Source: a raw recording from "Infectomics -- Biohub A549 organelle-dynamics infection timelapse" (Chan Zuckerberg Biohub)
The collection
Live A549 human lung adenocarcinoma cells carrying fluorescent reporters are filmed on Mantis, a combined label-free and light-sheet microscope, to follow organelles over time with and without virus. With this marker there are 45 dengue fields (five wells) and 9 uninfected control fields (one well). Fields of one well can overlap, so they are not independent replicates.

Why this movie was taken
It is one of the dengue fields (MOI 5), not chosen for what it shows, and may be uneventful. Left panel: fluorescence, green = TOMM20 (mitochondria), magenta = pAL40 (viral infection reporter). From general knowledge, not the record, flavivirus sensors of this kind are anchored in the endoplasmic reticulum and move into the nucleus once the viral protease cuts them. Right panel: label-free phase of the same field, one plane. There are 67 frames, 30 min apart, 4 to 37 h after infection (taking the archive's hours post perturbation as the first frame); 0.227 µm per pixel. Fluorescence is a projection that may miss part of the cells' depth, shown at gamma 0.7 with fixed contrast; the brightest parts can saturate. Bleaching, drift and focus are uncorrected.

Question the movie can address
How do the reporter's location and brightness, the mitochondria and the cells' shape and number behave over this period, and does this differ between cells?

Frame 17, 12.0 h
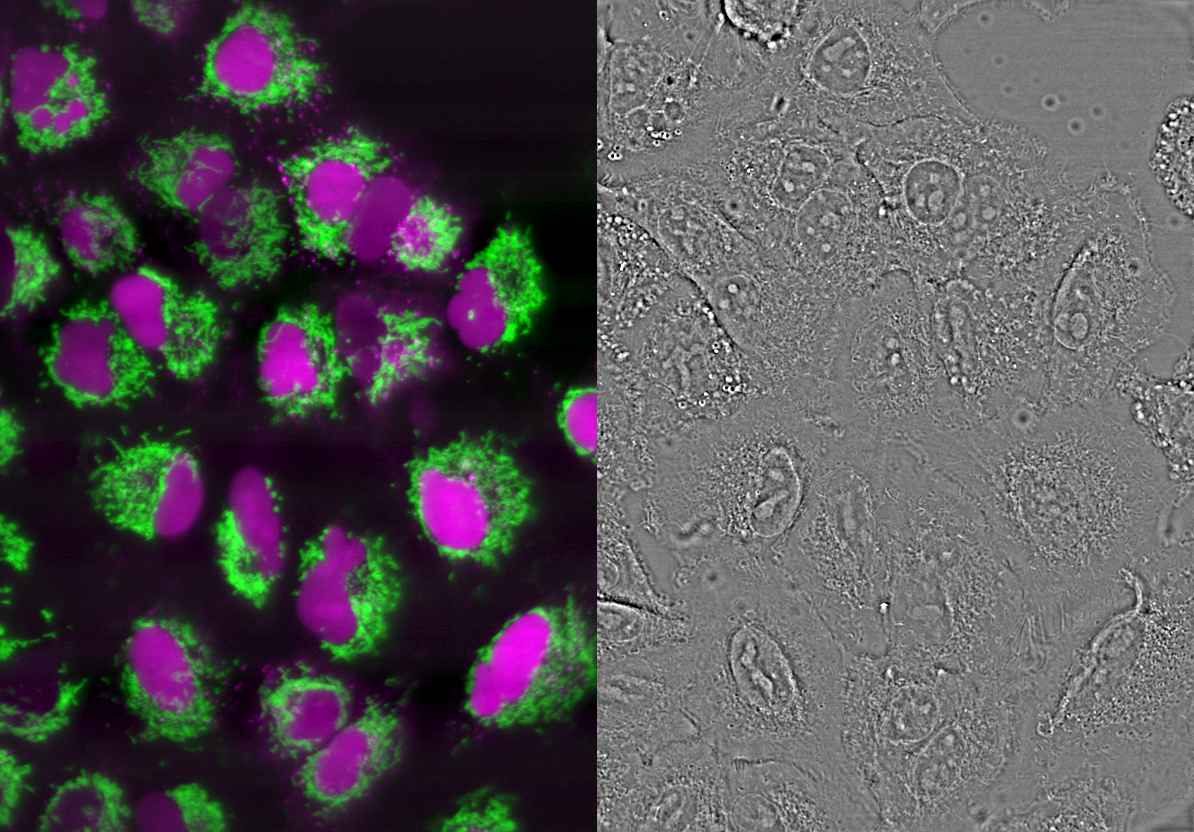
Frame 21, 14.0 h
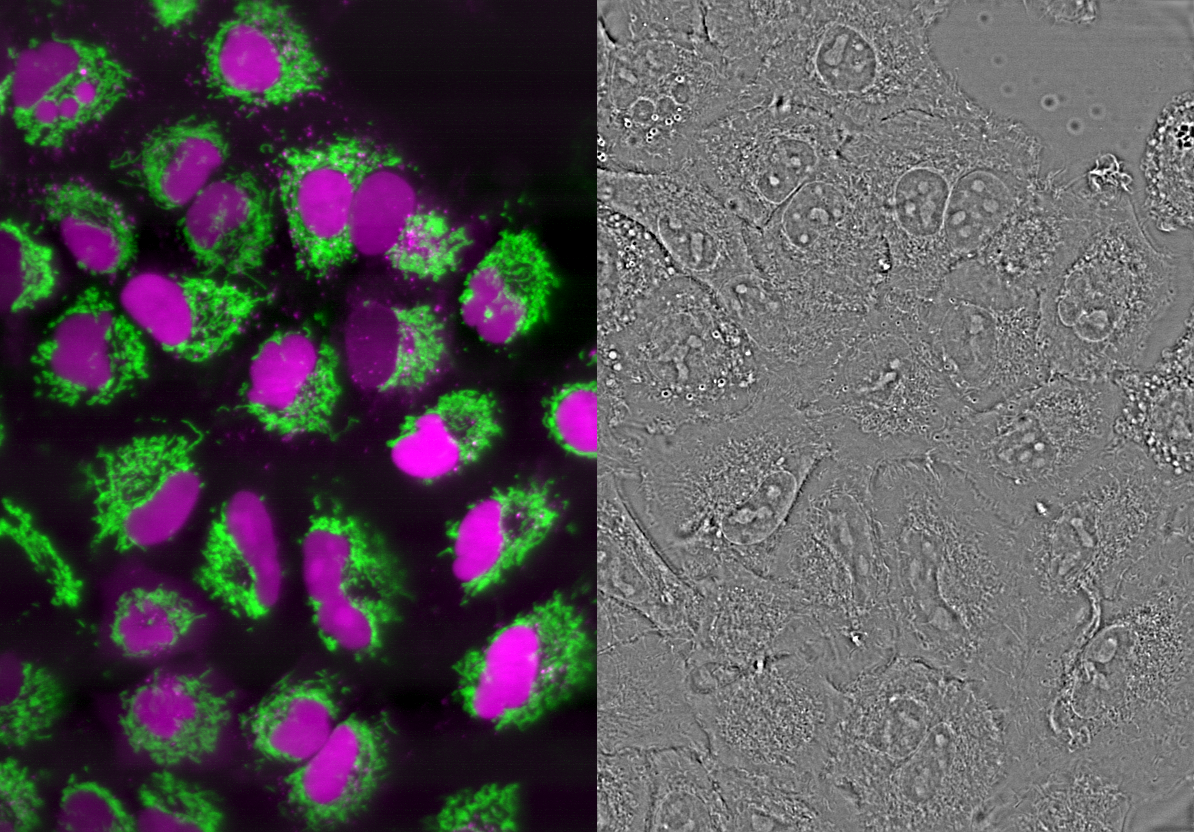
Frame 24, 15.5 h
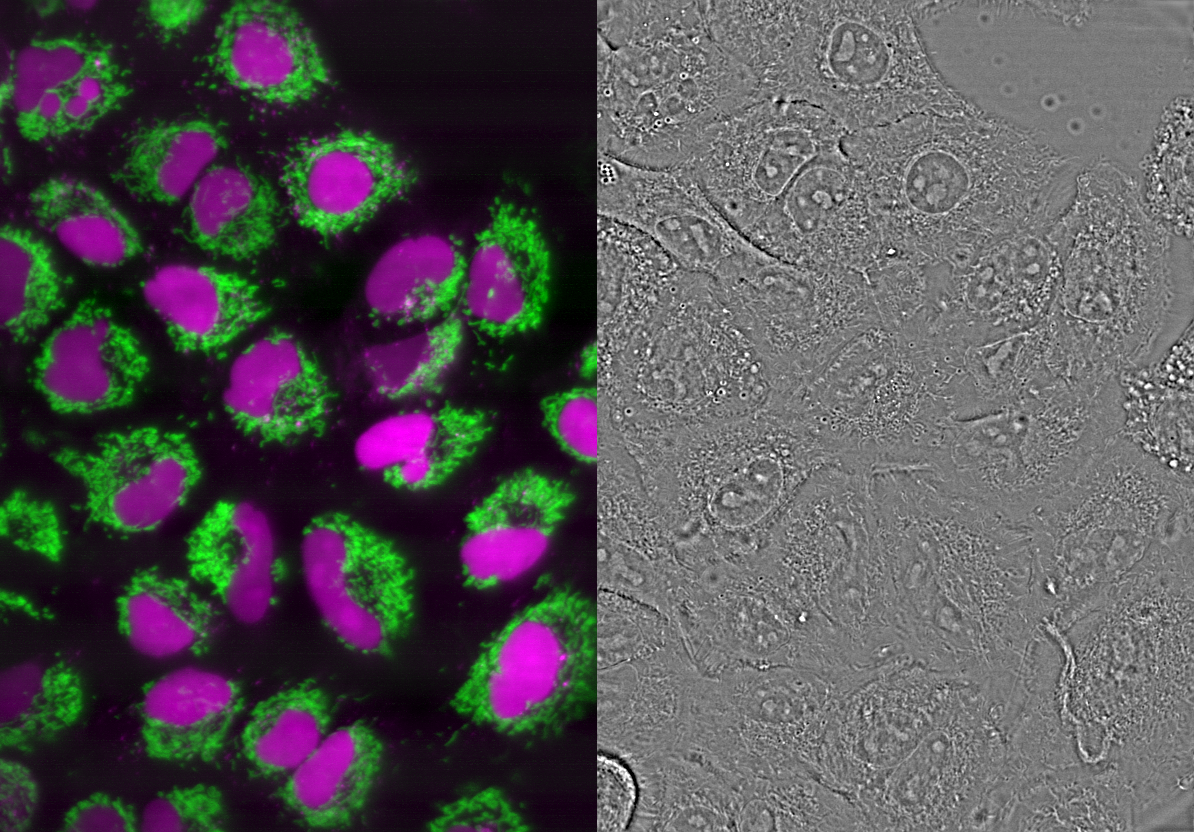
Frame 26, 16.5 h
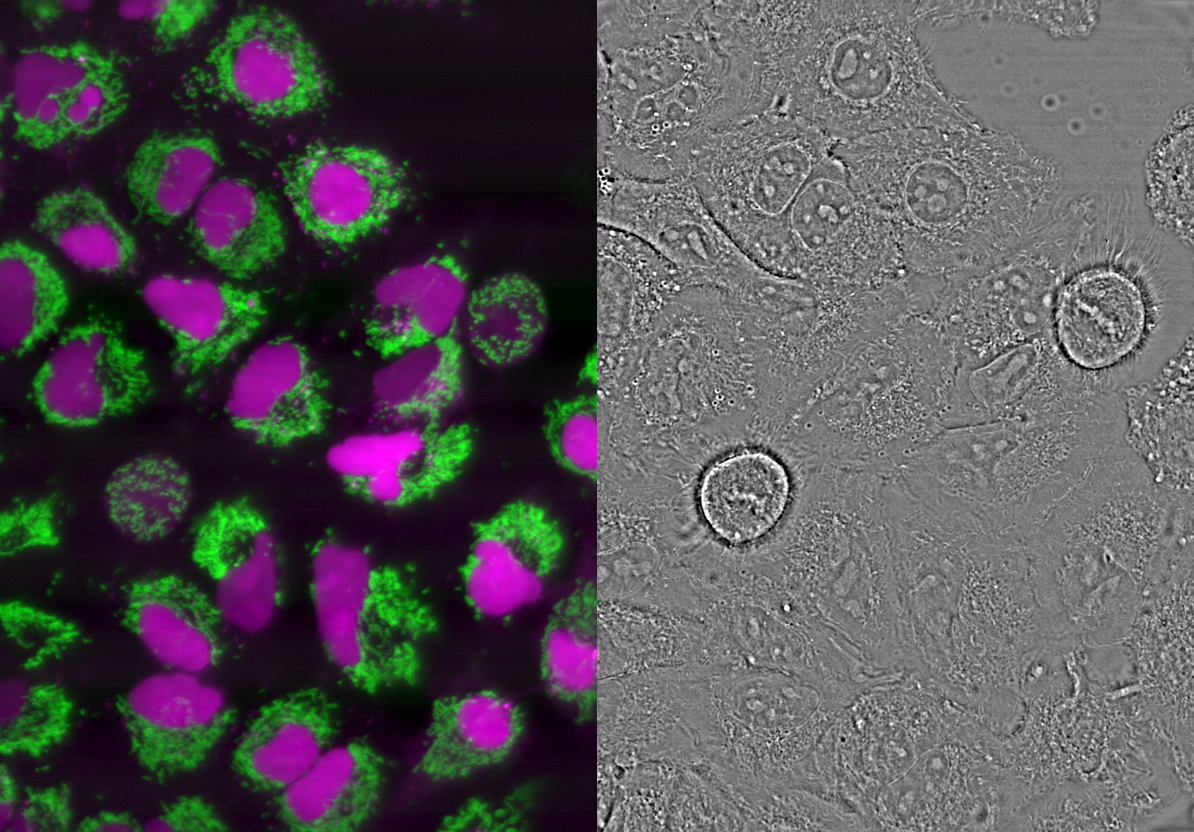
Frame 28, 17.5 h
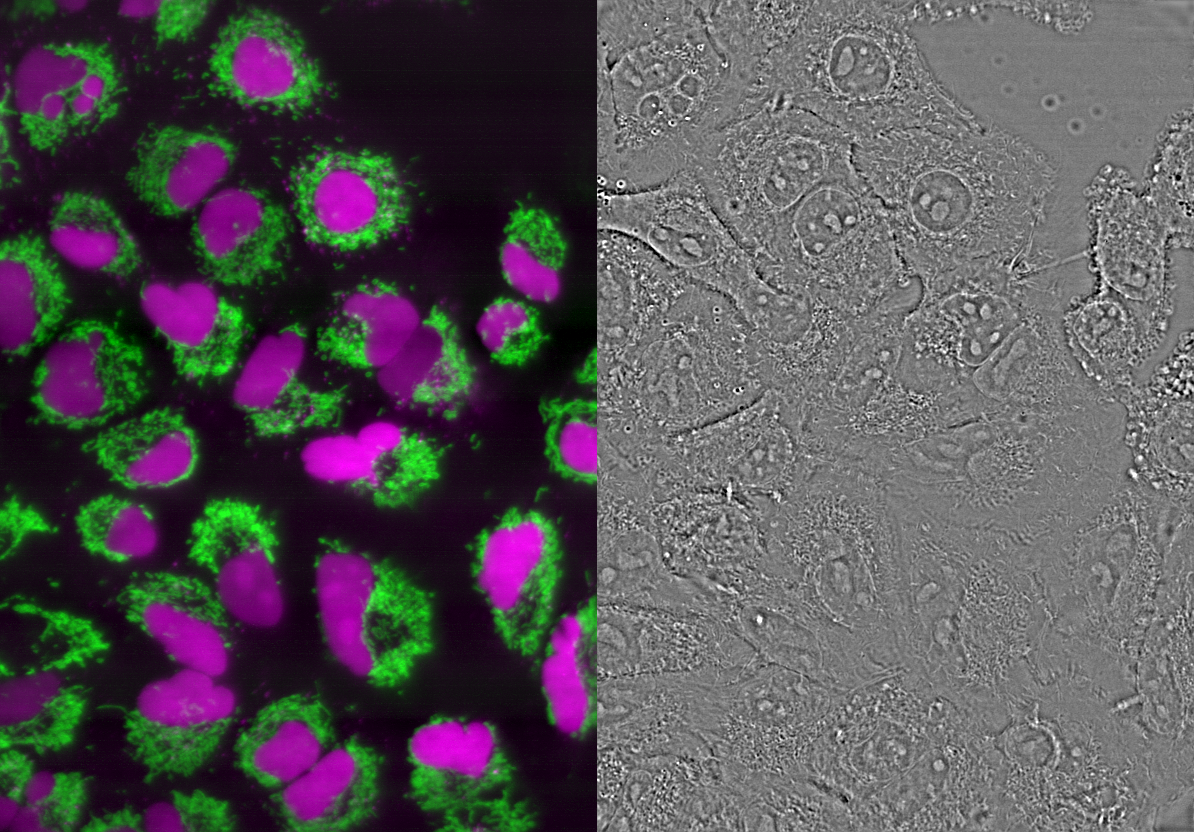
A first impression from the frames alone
The last cell to move pAL40 into its nucleus appears to become one of the brightest survivors. Seen: at 12 to 16.5 h this nucleus is the dimmest in its neighbourhood and pAL40 still lies among its mitochondria. Followed through its contact with its sister (17.5 to 19 h), it appears to become the nucleus whose mitochondria lie on the outer side. That nucleus brightens steadily from about 20 h, is clearly bright by 24.5 h and is among the brightest from 28.5 to 37 h. Most other nuclei are flat or fading over those hours. The sister it touched stays dim and kidney-shaped. The notes treat the laggard and the bright late migrant as unrelated and describe a general plateau. Inference: late infection, delayed protease activity or renewed reporter synthesis may let a cell keep accumulating cleaved reporter while the rest have finished. If so, the plateau is a property of each cell's own clock and is not only bleaching.

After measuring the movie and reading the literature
Late-responding sister cell ends four times brighter
Of two daughters of one dengue-exposed cell, the one whose infection sensor entered the nucleus hours later kept gaining signal and ended about four times brighter than its fading sister, but other late cells usually did not end bright.

What cannot be tested here comes first: there is no viral stain, no measure of reporter synthesis and no bleaching control for the nuclear pool. Cause and mechanism stay untested.

What is seen is one pair of sisters. A cell divides at about 5.5 h, and the daughters were followed at close spacing, every frame through their later contact, to 37 h. The dim one slides past the other without losing the brightness edge or its outer mitochondria. The first reader's identity claim holds. The sister fills first, peaks at frame 23 and fades. The laggard crosses it at frame 32, about doubles by frames 42-45 and then levels off. Their ratio runs from 0.49 to 4.0. The laggard goes from dimmer than 31 of 32 segmented objects at frame 17 to one with only 1-2 brighter from frame 42. Integrated nuclear signal doubles, so compaction does not explain the rise, though it adds to the peak. Depth in the projection remains possible.

Does it generalise? The late rise partly does. In other dengue movies, 4 of 5 nuclei tracked from before a late shift rose by 1.7 or more; only 1 of 54 early shifters rose by more than 1.3. B2 gave no case. Ending bright does not generalise: of 10 nuclei classed late, only the laggard ended in the top three and 3 reached their movie's median. Aligned to their own shift, later nuclei gained less. Half of the late class had tracks that began after separation, so it is weak, and fields are few.

The reader's inference is therefore partly supported. Cells do start at different times, and a field plateau hides cells still rising. But objects in the uninfected control also fade (0.81), so bleaching or ordinary loss is not excluded as a large part of the others' decline, and timing does not explain why this cell ended so bright. Low, flat perinuclear signal and a rising wide-area sum favour new synthesis over emptying of a store; thin ER may be under-counted.

Sisters are the part most worth following. Of four pairs looked at, two were discordant, including one in B4 where only one daughter had filled by the end (0.196 and 0.043), and two matched. The pairs were not sampled systematically.

The nearest paper opened, on FlavER, already shows nuclear entry from about 8 h and per-cell half-maximum times. Sister comparison was not found in the passages read. This is a real, well-tracked single case of known asynchrony.

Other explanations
1. IDENTITY SWAP at frames 27-31. Against: continuous half-hour frames, brightness edge, mitochondrial side. About 4%.

2. DEPTH, COMPACTION OR LOCAL LIGHT. Against compaction as main cause: integrated signal doubled. Against local light: a neighbour fell from 0.64 to 0.44 while the laggard rose and its mitochondrial signal stayed flat, 0.35 to 0.34. For: another neighbour rose to 0.43, and a projection can miss depth. About 10%.

3. REDISTRIBUTION of a fixed pool from thin ER. For: thin ER may be under-counted before cleavage, and sums before frame 32 are unreliable. Against: perinuclear pool low and flat while the nucleus doubled; wide sum rose. About 25%.

4. BLEACHING AND LOSS. Cannot raise a nucleus, but the control's 0.81 against 0.69-0.95 in dengue fields means the others' fading need not be due to infection.

5. REGRESSION TO THE MEAN OR MIXED WINDOWS. Contributes to the pooled correlation; it weakens from 0.41 to 0.30 in the independent window.

6. UNEQUAL INHERITANCE of virus, or cell-cycle or innate state. Untested. Nuclear and perinuclear reporter were similar early (perinuclear 0.26 and 0.28 at frame 8), against grossly unequal reporter.

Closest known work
Nearest: PMC9640912 (opened in passages). FlavER, an ER-anchored flavivirus protease reporter in U2OS cells, DENV at MOI 10. Same: cleavage-driven nuclear entry from about 8 h, rising nuclear signal, half-maximum time determined in 23 single cells (by caption, Figure 7D). Differs: 20 h film; reports a linear rise; no sister or late-cell analysis in the passages read. Left as new: following sisters after division and finding some discordant.

PMC12336820 (opened in passages): same reporter family; nuclear signal from about 12 h rising steadily; a slow site catches up by 24 h. No sister analysis in the passages read.

PMC8177694 (opened in passages): dengue-positive cells differ in RNase L activation and mRNA export; a possible, untested cause of unequal reporter synthesis.

PMC5671993 (not opened, abstract): onset of herpes simplex gene expression varies by more than 3 h between cells.

PMC12279179 (not opened, abstract): host translation is almost completely repressed in flavivirus infection; a possible reason for the end of gain.

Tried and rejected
- 'Late means brightest': 1 of 10 late-classed nuclei in the top three, 3 of 10 at or above their movie's median; rho with aligned peak -0.16, p=0.12. Rejected.
- My earlier statement that late shifters as a class gained (fold 1.57, n=10) is narrowed: 7 of 10 gained, 6 by more than 1.3, but 5 of the 10 began as tracks already separated.
- 'Late cells take longer to rise': rho with frames to peak -0.22, p=0.04, the opposite direction.
- Automatic segmentation for the laggard merged it with its sister at frames 28-30 and leaked before frame 24; those areas and integrals were not used.
- Whole-cell sums before frame 32 swing (213-786) because of neighbouring masks and were not used; the sister's sums are noisier.
- Control nucleus/cytoplasm crossings are not meaningful, as ER fragments are segmented.

